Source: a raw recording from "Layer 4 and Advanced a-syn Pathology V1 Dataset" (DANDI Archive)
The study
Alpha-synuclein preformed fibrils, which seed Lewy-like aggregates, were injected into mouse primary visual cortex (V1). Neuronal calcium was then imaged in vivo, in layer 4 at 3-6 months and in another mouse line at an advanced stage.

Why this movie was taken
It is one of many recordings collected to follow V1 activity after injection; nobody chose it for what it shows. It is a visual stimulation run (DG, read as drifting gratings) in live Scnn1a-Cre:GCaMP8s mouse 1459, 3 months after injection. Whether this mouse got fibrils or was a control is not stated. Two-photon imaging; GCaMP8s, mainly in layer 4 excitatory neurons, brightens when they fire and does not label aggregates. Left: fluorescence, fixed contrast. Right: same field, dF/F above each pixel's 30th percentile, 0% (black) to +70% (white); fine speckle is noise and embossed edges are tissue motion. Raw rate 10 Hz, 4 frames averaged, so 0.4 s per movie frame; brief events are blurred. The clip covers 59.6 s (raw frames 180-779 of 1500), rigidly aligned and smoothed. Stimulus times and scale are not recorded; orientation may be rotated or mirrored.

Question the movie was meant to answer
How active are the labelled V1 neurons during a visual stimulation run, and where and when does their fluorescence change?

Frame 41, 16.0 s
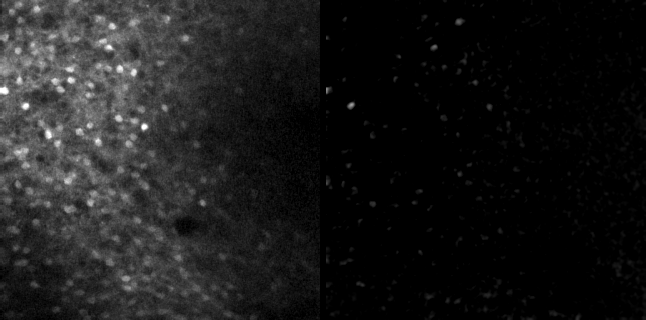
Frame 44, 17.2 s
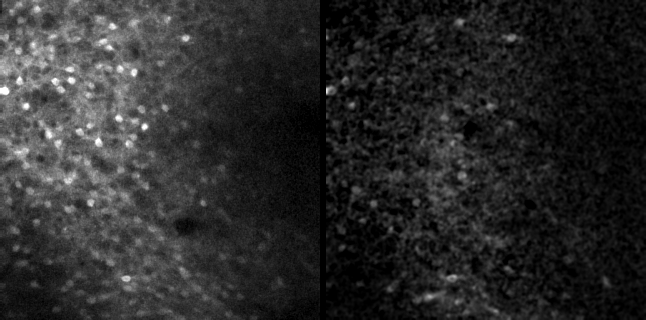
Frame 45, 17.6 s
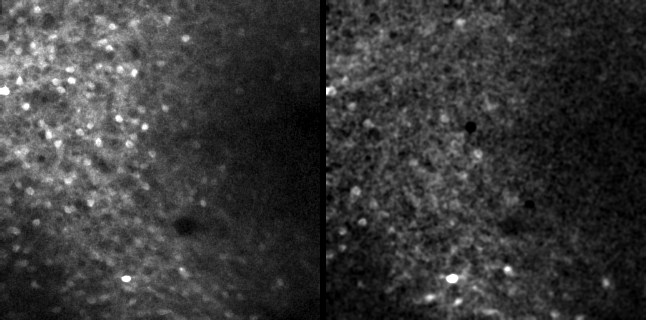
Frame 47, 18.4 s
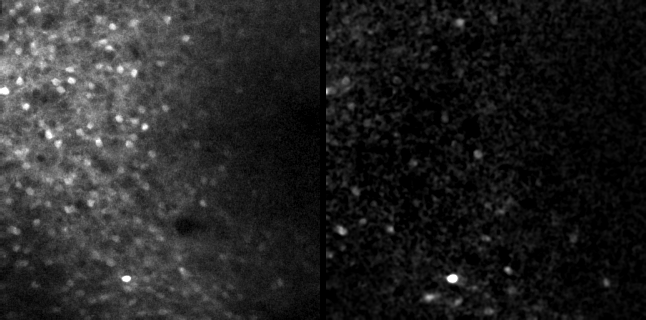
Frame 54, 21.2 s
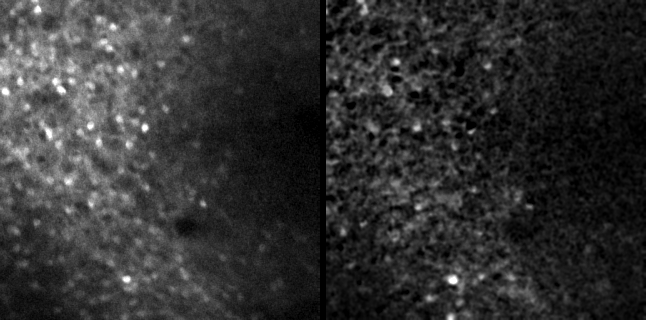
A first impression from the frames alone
One bright soma stays flat while nearly everything around it rises, so it could serve as an internal control for the field-wide signal. Seen: at 17.2-17.6 s this soma is a sharp, round dark spot in dF/F inside strong haze, with no paired bright edge as a shift would give. A uniform gain change should raise it by the same fraction. Inference: either the wider rise is not pure gain, or this cell was actively suppressed against it, or its pixels are clipped. Established: neurons that overexpress GCaMP and fill their nuclei can be bright with weak responses, but that alone would not cancel a gain change.

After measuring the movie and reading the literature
Dark cell was already fading, not flat
A bright nerve cell that looks switched off while its surroundings light up had been fading for several seconds beforehand, and it brightened in 8 of 9 other surges of its surroundings, so it cannot serve as a steady reference.

Two things must be said first. The cause of the fade described below cannot be tested here, because there is no depth marker or stack, and the population test for axial movement came out against it. And all of this concerns one event in one cell, with a second cell alongside.

At 17.2-18.0 s nearly the whole labelled field brightens by about a fifth. One resting-bright soma stays black in the dF/F panel, a neat disc in haze. The first reader took it for a flat cell, usable as an internal control.

The disc is genuine: three frames, round, no bright partner edge, local residual shift at most 0.1 px. Its core had the lowest fractional step of 194 cells, -2% while its annulus rose 18%.

The cell was not flat. Its own signal (rim minus annulus) had fallen from about 195 units to about 115 before the rise, reached about 95 during it, bottomed at the motion event at 19.6 s and largely recovered by frame 54. The loss across the rise, 18 units, was no steeper than four of the five preceding 3-frame steps.

The display made the disc. dF/F is floored at each pixel's 30th percentile, so a dimmed cell that falls further and one that rises a little both look black. The second black soma actually rose 12 units against 17 around it. Among 155 bright cells, 2 of 11 already dimmed by at least 25% went black, against 0 of 144 others; yet 9 dimmed cells did not, so dimming was not sufficient. Averaging four raw frames hides any faster event.

The reader's refuting test was a trace that rises in proportion in most other cycles. The soma's dF/F rose in 8 of 9 other surges, but its raw rim rose by at least its annulus's fraction in only 5 of 9. It follows its surround, only roughly in proportion. That is enough to reject it as a control. Clipping alone does not explain the disc: the raw-derived panel reaches 42% in this soma.

Axial movement, a known hazard in awake mouse V1 (PMC7318612), is hinted at by dips of both dark somata at three motion events, but a fourth low-correlation frame, 130, shows no dip in the first soma. A slow fall in activity is equally possible. Suppression tied to the rise is not excluded but is unlikely.

Whether the field rise is gain or neuropil stays undecided; V1 neuropil is known to be coherent and to leak into somata (PMC5519560). Other movies cannot test this cell, and no source paper was found.

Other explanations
1. Suppression locked to the field rise. For: own signal falls 18 units across the step, and the core's fractional step is the lowest of 194. Against: the fall continues the existing slope and is within ordinary fluctuations; dF/F rose in 8 of 9 other surges. About 0.06. One event only.
2. Clipping alone. The display ceiling compresses the left-panel core. The dF/F panel, made from raw data, reaches 42% in this soma, so the detector was not pinned. About 0.02. Raw values were not available to me.
3. In-plane shift. Residual local shifts are 0.1 px or less in frames 44-46, no paired bright edge. About 0.03.
4. Inert, overexpressing or nucleus-filled cell. Its dF/F ranges from 0 to about 40% and usually rises with its surround. Nuclear filling untestable without a stack. About 0.04.
5. Field rise as pure gain: separate and undecided. Rise fractions are similar (0.20-0.24) across x 10-220 px, which suits gain. Against: 28 bright unclipped cells gain a median 9% in excess signal, and the wider set's interquartile range is -3 to 25%, against 22% in annuli. One dimming cell cannot decide it.

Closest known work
Nearest: PMC7318612 (opened in part). Axial movement in awake mouse V1 changes fluorescence without activity, shifts commonly up to 5 um, false negative correlations with running. Same: a candidate cause of the dimming. Differs: synapses, with a vessel reference volume; no depth marker here.
PMC5519560 (opened in part). In mouse V1 layer 2/3, neuropil is more reliable than nearby somata, coherent over at least 200 um, and leaks into soma ROIs (scale 0.6). Same: a broad signal out of step with one soma. Differs: layer, indicators; no single fading soma in the passages read.
PMC8643497 (opened in part). Calcium imaging after striatal fibril seeding, with a red registration channel and neuropil correction; the passages read do not address this phenomenon.
What is left as new: nothing beyond one unexplained transient fade in one cell.

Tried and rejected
Population test for axial drift came out against it. The r 0.93 between the dark somata was set aside as selected: 10 of 165 cells including the target exceed 0.7, and 18 fall below -0.6, in that window. The first vessel ROI was misplaced; the darkest point rose 34.2 to 39.2 units, too dependent on dark level to separate gain from haze. Disc narrowing as a focus test was dropped: the first soma is clipped at centre and the unclipped one keeps its shape while scaling down. The clipped core's cycle slope of 0.3 goes against proportional following but is compressed by the display ceiling. One script failed part-way and was rerun.

